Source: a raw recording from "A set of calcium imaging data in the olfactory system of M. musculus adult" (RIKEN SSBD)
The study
In vivo two-photon GCaMP imaging of the adult mouse olfactory system, from sensory neurons to mitral/tufted cells, comparing activity during nasal airflow and during odors at several dilutions.

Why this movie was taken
It is one trial of a concentration series with octylamine, 'Pna' and blank trials. The mouse is tracheotomized and artificially sniffed, one 0.6 s cycle at a time (inferred). GCaMP3 (brighter when calcium rises) is in olfactory bulb mitral/tufted cells, inferred to be dendrites in glomeruli. The odor is 'Pna' (probably phenethylamine) 1:2700, read from the file label. Stimulus times are not recorded; onset at about 55 s is inferred from sampled trials of the series. Both panels show the same 509 x 24 µm strip, 0.66 µm per pixel. Top: fluorescence, gray. Bottom: dF/F against the mean of 48-53 s: black no change, red +30%, yellow +80%, white +150% or more, blue -25%, cyan -50%; 4 µm blur, detector offset not subtracted. Each of 207 frames averages 3 scans, 0.106 s apart, covering 48.0-69.8 s of a 73 s recording. No motion or bleaching correction. The trial was not chosen for what it shows.

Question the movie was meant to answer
Does calcium in the strip change around the presumed odor time or with the sniff cycle, and if so where, when and in which direction?

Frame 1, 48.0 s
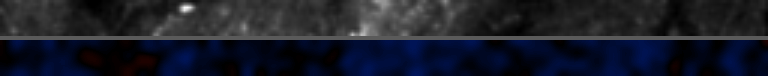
The strip crosses the glomerular layer of the olfactory bulb, where mitral and tufted cells probably spread their apical dendritic tufts. Each glomerulus normally collects axons from sensory neurons expressing one receptor type. Those axons release glutamate onto the tufts, and periglomerular and short-axon cells shape the outcome by inhibition. Depolarization and spikes that spread into the tuft admit calcium, which GCaMP3 reports with a lag of tenths of a second. Because the mouse is tracheotomized, nasal airflow is set by the artificial sniff rather than by breathing. Airflow alone can drive the bulb, since many sensory neurons in mice also respond to mechanical pressure. The trial asks whether dilute Pna, probably phenethylamine, a ligand of high-affinity trace amine receptors, adds excitation or suppression to that rhythm, and in which glomeruli.

Now, about 7 s before the presumed odor, the dendrites are at rest or between sniff-driven inputs. Fine, mottled neuropil is brighter near mid-strip, which may reflect denser tufts or more indicator as much as activity. Calcium signal sits slightly below the 48-53 s mean over much of the strip, with only a weak rise in one patch near the compact bright spot. A widespread small deficit could be a sniff-cycle trough, but noise, tissue motion or drift could also produce it, and one frame cannot decide.

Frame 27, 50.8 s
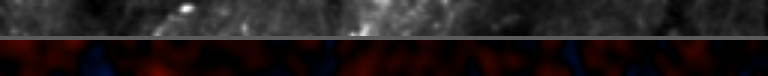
The dendrites' calcium signal is beating with the artificial sniff before any presumed odor. The bright mid-strip tufts crest at 48.2, 48.8, 49.4, 50.0 and 50.6 s, reaching about +7 to +12%, and fall to about -6 to -9% between, so one cycle takes 0.6 s; now they are just past a crest. Much of the strip follows the same beat more weakly, at roughly half the mid-strip size or less. Such a regular up-and-down course rules out slow drift as the cause of the initial small deficit.

Airflow is the likely source: each sniff could excite mechanosensitive sensory neurons (airflow-locked input without odor is known, PMC7378796), whose glutamate depolarizes the tufts before calcium is cleared. The mid-strip tufts probably receive stronger input. The strip-end tufts on the bright-spot side crest about 0.1 s later than mid-strip, as expected if glomeruli differ in sniff phase rather than brightening together with tissue depth. GCaMP3 followed calcium decays of about 0.2 s in heart cells (PMC4630588), so falls this quick need no movement, though a small depth contribution cannot be excluded.

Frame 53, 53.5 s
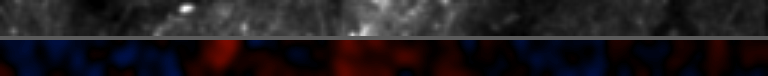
The tufts keep cycling with each sniff before the presumed odor, and different stretches keep different time. The mid-strip tufts crest at 51.2, 51.8, 52.4 and 53.0 s, at about +3 to +8%, and drop to about -9 to -11% at 51.5, 52.1, 52.7 and 53.3 s. The strip-end tufts follow roughly 0.1 s behind. At 52.6 s mid-strip has already turned down to about -5% while tufts beyond it are still near +5%. A patch near the bright spot rises to about +10% at 53.0 s and stays raised through the next mid-strip trough, so a slower local rise is starting there on top of the rhythm.

The repeated lag weakens a uniform brightness or depth shift as the cause. Glomeruli probably differ in when airflow drives them and how strongly local inhibition cuts that drive short. The cycle equals the 0.6 s sniff, so no slower breathing rhythm is needed to explain it.

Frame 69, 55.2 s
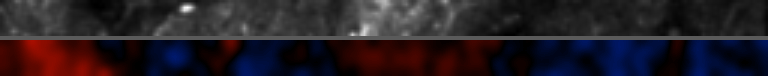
The tufts at the strip end on the bright-spot side may be starting an odor response. Until 54.9 s their calcium signal alternates by about 5% around the mean with each sniff, high at 53.7, 54.4 and 54.9 s and low between. At 55.2 s, when their next low is due, they instead climb to about +13%, while neuropil beside the bright spot and tufts beyond mid-strip sit in their usual trough near -5%. This fits sensory input reaching one glomerulus near the presumed odor onset, but a single time point could also be a strong sniff or local motion.

Mid-strip tufts keep their sniff beat, from about -10% in troughs to +5% at crests. They too leave their trough now, at about +6%, roughly when the next sniff should lift them, so their rise is not yet distinctive.

The patch near the bright spot drifts up to about +15% by 54.9 s, then falls to near its mean by 55.1 s; it began too early to be attributed to Pna.

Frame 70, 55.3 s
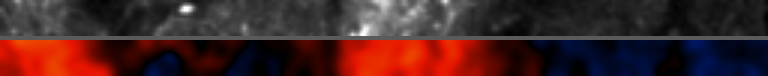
The tufts in two separate stretches are now strongly excited, which strengthens the case for an odor response. Within about 0.1 s, calcium signal in the bright mid-strip neuropil jumps from about +6% to +31%, while the strip end that began rising one frame earlier goes from about +13% to +33%. Both exceed the sniff swings before it, which stayed within about 12% of the mean. The mid-strip domain is about 100 µm wide, the size of a mouse glomerulus, so each stretch is probably one glomerulus whose sensory axons have released a synchronized burst of glutamate. The strip end leads slightly, the reverse of its usual lag behind mid-strip, which could mean stronger or earlier odor input.

In a blank trial of this series, mid-strip also crests at this moment, but only to about +12%, while the strip end stays below its mean. Part of the mid-strip jump may therefore come from airflow or the switching of the odor line; the strip-end rise is better evidence for Pna.

Neuropil between them stays near its mean, and tufts beyond mid-strip remain 3 to 5% low, within their sniff range, so inhibition by the active glomeruli is not shown.

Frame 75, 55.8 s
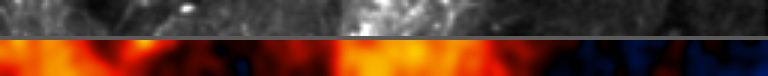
The odor response is holding through a whole sniff cycle and building on the next, as expected if Pna keeps reaching the sensory neurons with each sniff. The mid-strip tufts reach about +46% at 55.4 s, sag to about +33% at 55.6 s, then climb to about +59% now. GCaMP3 calcium signal does not return to baseline between bursts, so responses add up. The strip-end tufts make the same swing slightly later, from about +55% at 55.5 s to +45% at 55.7 s and back to +51% now, so both glomeruli are being driven sniff by sniff.

A small third site, in dim neuropil between the strip end and the bright spot, joins at 55.4 s and reaches about +50% at its core. It runs obliquely along fine processes, probably the edge of another glomerulus or a dendrite feeding one.

Structures hold their positions, making sideways motion an unlikely cause. Tufts beyond mid-strip stay near their mean, so the excitation remains selective. The blank trial gives mid-strip only about +20% at this time and the strip end none, so most of this excitation probably depends on Pna.

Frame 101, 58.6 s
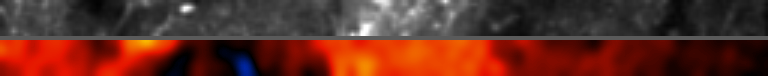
The odor-driven glomeruli answer every sniff while their calcium level slowly declines. The mid-strip tufts crest at 55.9, 56.6, 57.2, 57.8 and 58.4 s, from about +68% down to +62%, and sag to about +35-40% between; now they are falling from a crest. The strip-end tufts swing likewise but fade faster, from a crest of about +65% at 56.0 s to +38% at 58.5 s. The oblique third site is strongest at 56.6 s, near +90% at its core, then declines. Sensory adaptation, presynaptic inhibition of axon terminals or a weakening odor pulse could each cause this.

Tufts beyond mid-strip are recruited sniff by sniff, cresting at about +11% at 56.1 s, +15% at 56.6 s and +20-22% by 57.2-57.8 s, well above their earlier 5% swings. The blank trial shows no such gain there, so weak sensory input from Pna or lateral excitation probably drives it.

Tufts around a small spot beyond the bright spot stay near or slightly below their mean, down to about -15% at its core. In the blank trial the same stretch rises to about +20%, so Pna may bring inhibition here; a fine process shifting out of focus is the alternative.

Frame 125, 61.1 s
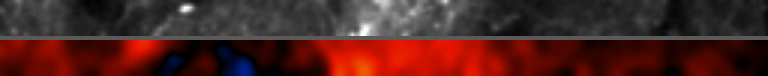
The odor response persists as a raised calcium level with one swing per sniff on top, so Pna is probably still reaching the sensory neurons in sniff-timed pulses. The mid-strip tufts crest at about +56-58% at 59.0, 59.6, 60.2 and 60.8 s and sink to about +28-32% between; they are in such a trough now. Their crests barely decline. The strip-end tufts crest near +30% each time and are at about +14% in their current low, a weaker but still sniff-driven response.

Mid-strip leads: at 59.4 s it is already rising again, near +48%, while strip-end, oblique and far tufts are still in their trough. They follow by about 0.1 s, as the strip end did before odor, so the glomeruli keep different sniff phases throughout. The far tufts crest near +20% with each sniff, supporting real but weaker recruitment.

The low spot ripples with the sniffs too, between about its mean and -6%, deeper at its core. It is therefore held down rather than silent, which fits inhibition, though a lasting focus shift remains possible.

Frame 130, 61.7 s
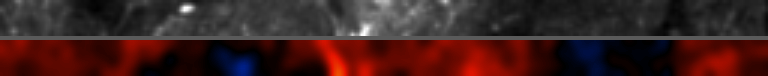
The mid-strip tufts go through one full sniff swing that is weaker than those before, so the odor drive is probably ending. Calcium signal climbs from about +29% to +46% at 61.3 s, against +57% one sniff earlier, then falls past its usual trough near +28% to about +14% now, its lowest since the response began. Falls of 25-30% within 0.3 s have followed every crest, so the speed is nothing new and needs no tissue movement. An oblique band at the mid-strip edge fades much less, staying near +30%.

Strip-end tufts crest near +23% at 61.4 s, again about 0.1 s after mid-strip. Tufts beyond the dark gap also reach about +23% then, roughly twice any earlier crest of theirs, just as mid-strip weakens. An offset response is possible; some interneurons around glomeruli fire when odor ends (PMC3578271). The blank trial lacks it there.

Tufts between mid-strip and the gap fall to about their mean while those beyond it stay raised. The low spot nears its mean at 61.3 s and dips again, following the sniff.

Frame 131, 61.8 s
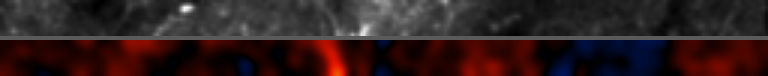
The mid-strip tufts are still losing calcium signal, and for the first time since the response began the domain is back near its pre-odor mean. Signal falls from about +14% to +4% within 0.1 s, far below the +28-32% troughs of the preceding sniffs, so the raised level under the swings has gone as odor input stops or is cut off. The moment is also the sniff trough, as the blank trial shows, so the next sniff must test whether drive returns.

Strip-end tufts drop too, to about +4%, and those beyond the dark gap ease to about +9%. Tufts between mid-strip and the gap are slightly below their mean.

The oblique band stays near +30%. It has been bright since early in the odor response and now stands out because the domain beside it dims, so it is probably a separate dendrite with longer-lasting calcium rather than one newly moved into focus.

The low spot and the patch beside it rise to or slightly above their means just as mid-strip quietens. Release from inhibition would fit, but so would the return of fine processes to focus.

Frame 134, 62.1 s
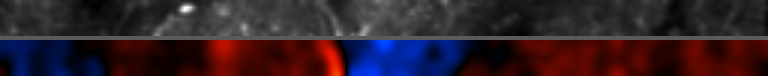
The two glomeruli that Pna drove most strongly have now fallen below their pre-odor level and miss a sniff. The mid-strip tufts sink steadily from about +4% to -13%, and the strip-end tufts reach about -6%. The crest due near 61.9-62.0 s does not appear in either. The sniff itself continues, because tufts between mid-strip and the dark gap, neuropil beside the bright spot and tufts beyond the gap all crest at about +10 to +17% around then. The blank trial also keeps a small mid-strip crest at 61.9 s. So airflow drive is probably blocked locally, by feedback inhibition outlasting the excitation, by adapted sensory neurons or by less transmitter release from their axons; simple clearance of the odor calcium masking a small crest could contribute.

The low spot and the patch beside it, held near their means during odor, now rise by about 10% or more. Release from inhibition could explain that.

The curved fiber at the mid-strip edge keeps its brightness while the processes beside it dim, so contrast, not refocusing, makes it stand out. The mid-strip level is still only slightly below its pre-odor troughs.

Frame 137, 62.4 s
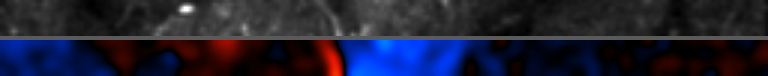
The mid-strip tufts are being pushed further below their resting calcium level, so suppression after the response looks more likely than a simple return to rest. Their signal falls from about -13% to -19% at 62.3 s and -22% now, with no sniff crest, about twice the depth of the pre-odor troughs. Such a drop is possible if airflow normally keeps these tufts partly active. Periglomerular inhibition or reduced transmitter release from sensory axons could remove that drive.

A blank trial also dips in mid-strip at this time, to about -19% at a sniff trough, but from a crest near -5%. Depth alone is therefore not specific to Pna; the loss of the crest is what sets this trial apart so far.

The strip-end tufts also sink, to about -10%. Tufts beyond mid-strip and neuropil beside the bright spot lose their weak excess and come near their means, as expected after a passing sniff crest, and rise little or not at all from release of mid-strip inhibition.

The curved fiber stays near +26%, sharply bordering the deficit, with its own brightness almost unchanged. A focus shift confined to mid-strip is not excluded, but structures keep their places.

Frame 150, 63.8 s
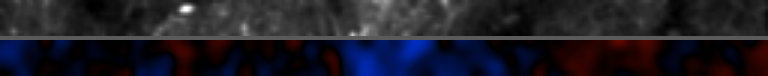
The mid-strip tufts stay suppressed for about two sniffs while their sniff response slowly re-emerges. At 62.6 s the crest is almost absent, at -20%; calcium is lowest at 62.9 s, about -26%. At 63.2 s a reduced crest lifts it to -16%, and after another trough near -22% it rises to about -9% now. The strip-end tufts behave similarly, lowest near -11% at 63.0 s, then cresting near -2% at 63.2 s and rising again now.

Tufts beyond the dark gap keep small crests at 62.6, 63.2 and 63.8 s, one per sniff, so airflow still reaches the nose while the mid-strip glomerulus answers little and then progressively more. Adapted sensory neurons, inhibited axon terminals or periglomerular inhibition could each explain this. In the blank trial mid-strip also sits low, averaging about -11%, but crests fully with every sniff; here it averages about -20%, so roughly half the deficit is not specific to Pna.

The curved fiber fades from about +26% to less than +10%, slowly and smoothly, while mid-strip falls and rises. Slow calcium clearance in a separate process fits this better than one focus shift shared by both.

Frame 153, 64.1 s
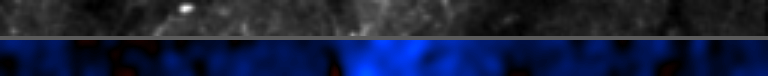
The mid-strip tufts fall back into a trough shared by most of the strip, so the rise at 63.8 s was one sniff crest on a lowered level. Their calcium signal drops from about -9% to -19%, less deep than the -22 to -26% of the preceding troughs, which hints that suppression has begun to ease. Tufts between mid-strip and the dark gap go from about +4% to -7%, those beyond the gap from +2% to -5%, and the strip end settles near -6%.

The common fall resembles the pre-odor sniff troughs and fits airflow drive pausing between sniffs. Mid-strip clearly receives that drive too, now with a swing of about 10%, half of its pre-odor size. Falls of this size and speed have followed each sniff while structures kept their places, so tissue movement is not needed to explain it, although a small depth component remains possible.

The curved fiber has faded to near its pre-odor level while the mid-strip level is no longer falling. The two therefore run separate courses, as expected for different processes.

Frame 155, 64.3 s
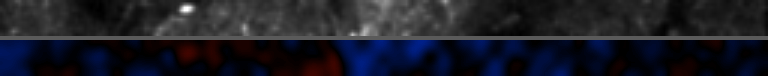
The tufts are climbing out of the shared trough together, probably as the next sniff's airflow input arrives, and mid-strip takes part although its level is still low. Its calcium signal eases from about -19% to -17% at 64.2 s, then rises to about -6%, already above the 63.8 s crest. This comes about 0.5 s after that crest, close to one sniff, which supports sniff-timed drive riding on a lowered level that is beginning to lift.

Neuropil between the bright spot and mid-strip goes from about -7% to its mean, with a small patch slightly raised against the mid-strip edge. Tufts on both sides of the dark gap return to within 3% of their means, while the strip end is still rising, at about -3%, later than mid-strip as in earlier cycles. The remaining step in signal at the mid-strip edge fits a glomerular border with different input or inhibition on each side. The structures hold their places through the rise, so sideways motion does not produce it.

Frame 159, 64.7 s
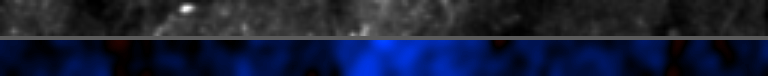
The mid-strip tufts complete another sniff cycle without fully regaining their resting level, so suppression continues beneath the airflow input but is easing. Their calcium signal crests at 64.4 s near -3%, then falls to about -17%. Both are slightly higher than in the cycle before, which crested near -9% and bottomed near -19%. Crests and troughs are each 0.6 s apart, matching the sniff period, so the underlying level is rising in small steps; the trough change alone is close to the noise.

Glomeruli turn down in sequence: neuropil between the bright spot and mid-strip and the mid-strip tufts are already falling at 64.5 s, when the strip end is at its crest, near +2%; the strip end follows about 0.1 s later and is at about -3% now. A staggered fall fits differing input or inhibition better than uniform depth movement.

Mid-strip remains lower than its neighbours, which dip only to about -5%, though its sniff swings were also the largest before odor, so only part of that contrast reflects suppression.

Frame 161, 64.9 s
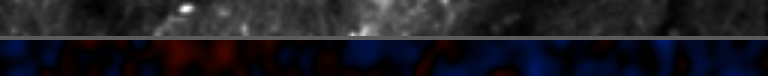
The tufts are rising with the next sniff input, and the mid-strip glomerulus comes closest to its pre-odor level since suppression set in. Its calcium signal goes from about -17% to -8% at 64.8 s and about -2% now. This rise follows the 64.4 s crest by about 0.5 s, so sniff timing holds. It already matches that crest, and the swing of about 15% is approaching the pre-odor size, which may mean inhibition is easing or sensory drive is returning.

Neuropil beside the bright spot rises with mid-strip or just ahead of it, reaching about +4% by 64.8 s. The strip end is at its low then, about -6%, and only now starts back. That preserved order supports glomeruli having different sniff phases. Tufts beyond mid-strip also lag, going from -6% at 64.8 s to -2% now. The repeated lag argues against a uniform depth shift as the cause of the rhythm.

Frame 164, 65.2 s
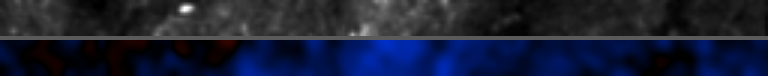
The mid-strip tufts complete another sniff-timed cycle in which both crest and trough sit higher than before. Their calcium signal reaches about its pre-odor mean at 65.0 s, 0.6 s after the last crest, then falls to about -7% and now to about -13%. Crests have climbed from about -9% at 63.8 s to -3% and -1%, and troughs have become shallower, from -19% to -17% and -13% so far. That fits airflow drive regaining strength while the suppression between sniffs lifts along with it.

The strip-end tufts rise to about +7% at 65.0 s, remain slightly raised as mid-strip falls, and return near their mean only now. They are again late to turn down, which supports a different sniff phase and argues against uniform depth movement.

Tufts on both sides of mid-strip also sink, to about -6%, so this trough is shared, as expected when airflow input pauses for the whole strip.

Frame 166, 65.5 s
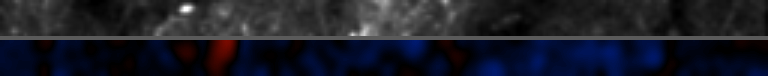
The mid-strip tufts are taking up the next sniff input from a trough shallower than the previous ones. Their calcium signal stays near -13% through 65.4 s, against -17 and -19% in the two cycles before, then rises within about 0.1 s to about -2%. Suppression is therefore easing between sniffs as well as at the crests, although each step is small. The rise comes about 0.4 s after the 65.0 s crest, so it should crest again on the 0.6 s sniff beat.

Neuropil between the bright spot and mid-strip rises at least as early, reaching about +6% in one patch, up to +13% at its strongest. The strip end is still low, about -3%, and tufts between mid-strip and the dark gap remain about -6%. This repeated order, with mid-strip and the patch ahead of the strip end and far tufts, fits glomerulus-specific sniff phases. Mid-strip makes such steep rises at every sniff, with structures in place, so depth movement is not required.

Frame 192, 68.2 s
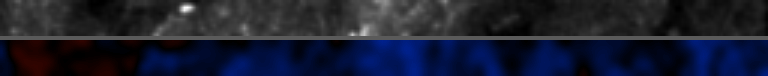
The mid-strip glomerulus regains its response to airflow sniff by sniff, so the suppression is ending. Its tufts crest at 65.6, 66.2, 66.7, 67.4 and 68.0 s, rising from about +3% to +7%, the first crests above the pre-odor mean since the odor response ended. Troughs between them lie at about -9 to -13%, and the tufts are falling toward another one now, at -9%. Both extremes match the swings before odor, as expected if sensory drive has returned or inhibition has eased.

The strip-end tufts crest near +6 to +8% about 0.1 s after mid-strip each time, and are still slightly raised now while mid-strip is low, so their later sniff phase has survived the odor response.

The narrow patch between the bright spot and mid-strip ripples with the sniffs around a slightly raised level, at about +3 to +9%, until 66.8 s, then loses that excess by 67.8 s. A slow local rise beneath the rhythm, as also seen before odor, or a focus shift would fit.

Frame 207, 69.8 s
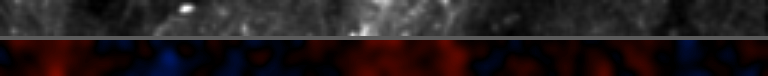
The mid-strip glomerulus is back to ordinary sniff swings, so the suppression has largely ended. Its tufts crest at about +6% at 68.5 s, +4% at 69.2 s and +7% now, with troughs of about -10 to -13% at 68.9 and 69.5 s. Every sniff produces a crest, and the range matches that before odor.

The strip-end tufts crest near +8% at 68.6 s and +7% at 69.3 s and are rising again now, about 0.1 s behind mid-strip as throughout. Shared troughs are expected, because airflow pauses for all glomeruli between sniffs.

Across the trial, two main glomeruli and a small third site were excited near the presumed odor time, and mid-strip then showed the deepest suppression before its airflow rhythm returned. A blank trial of the series clarifies the cause. The strip end and the third site hardly respond in it, so their excitation probably depends on Pna. Mid-strip responds to the blank too, to about +36% against +68% here, and afterwards also sits low, though without missing a sniff. Its response is therefore partly due to airflow change, odor-line switching or residual odor. One blank cannot settle the shares.

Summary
Sensory axons excite mitral/tufted dendrites within glomeruli, and local inhibition shapes the resulting calcium. Before 55 s the tufts beat with the 0.6 s artificial sniff, about ±10% in mid-strip and less elsewhere. From 55.2-55.3 s, two stretches, each probably one glomerulus, were strongly excited: the strip end and the roughly 100 µm mid-strip domain. Both kept answering every sniff for about 6 s. The strip end peaked near +65% at 56.0 s and faded to crests near +30%. Mid-strip crested at about +68% (55.9-56.6 s) and still at +57% at 60.8 s. A small oblique site between the strip end and the bright spot joined at 55.4 s, and tufts beyond mid-strip were recruited weakly, cresting near +20% from 57.2 s.

Mid-strip calcium collapsed after a last crest at 61.3 s, missed the next sniff and reached about -26% at 62.9 s. Sniff crests re-emerged from 63.2 s and grew while troughs became shallower, and by 66-69.8 s mid-strip was swinging around its pre-odor level again, so bleaching cannot explain the deficit. Inhibition, sensory adaptation or reduced transmitter release probably can.

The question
Yes for both parts, with the odor's share uncertain. Calcium rises near the presumed odor time at the strip end and mid-strip (55.2-55.8 s), and later falls below baseline, most deeply mid-strip (62.1-64.1 s). In a blank trial the strip end and the oblique site barely respond (about +10% at most), so their excitation probably depends on Pna. Mid-strip reaches about +36% in the blank, roughly half of the response here, and also sits low afterwards, at about -11% against -20% at 62-63.6 s; airflow change, line switching or residual odor could contribute. Around the low spot beyond the bright spot, tufts rise about 20% in the blank but stay near their mean with Pna, which may be inhibition. One blank and unrecorded stimulus times limit these comparisons.

Calcium follows the sniff cycle throughout: a 0.60 s rhythm explains about 95% of the fast mid-strip variation before odor, during it and late in the trial, and appears in the blank and three octylamine trials. Structures move too little in the plane to cause it; a depth component is not excluded. The percentages are rough because detector offset was not subtracted.

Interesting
1. Mid-strip and strip-end tufts miss a sniff near 62.0 s while their neighbours crest. The blank dips in mid-strip too but keeps its crests, so strong excitation may block airflow drive for about two sniffs within the same glomerulus. Confidence is moderate for the missing crest, low for inhibition as its cause. Repeated trials with imaging of sensory terminals, and blocking GABA-B receptors, could separate presynaptic from postsynaptic causes.

2. Glomeruli keep different sniff phases: the strip end follows mid-strip by about 0.1 s before odor, during most of the response and after it, and before odor in all five trials examined. Only the odor onset reverses this, with the strip end slightly ahead. Different sensory latency or inhibition could set the lag. Confidence is high for the lag, low for its cause. Recording the sniff and varying airflow speed would test it.

3. A curved fiber bordering mid-strip brightened with the odor response, kept its brightness while that domain collapsed, and faded smoothly from about 62.8 to 64 s. It stays raised after odor in the octylamine trials as well but hardly in the blank. It may be a dendrite of a neighbouring glomerulus with longer-lasting calcium. Confidence is moderate that it is activity rather than refocusing, low for its identity. Volumetric imaging, with tracing of the fiber to its cell, would decide.

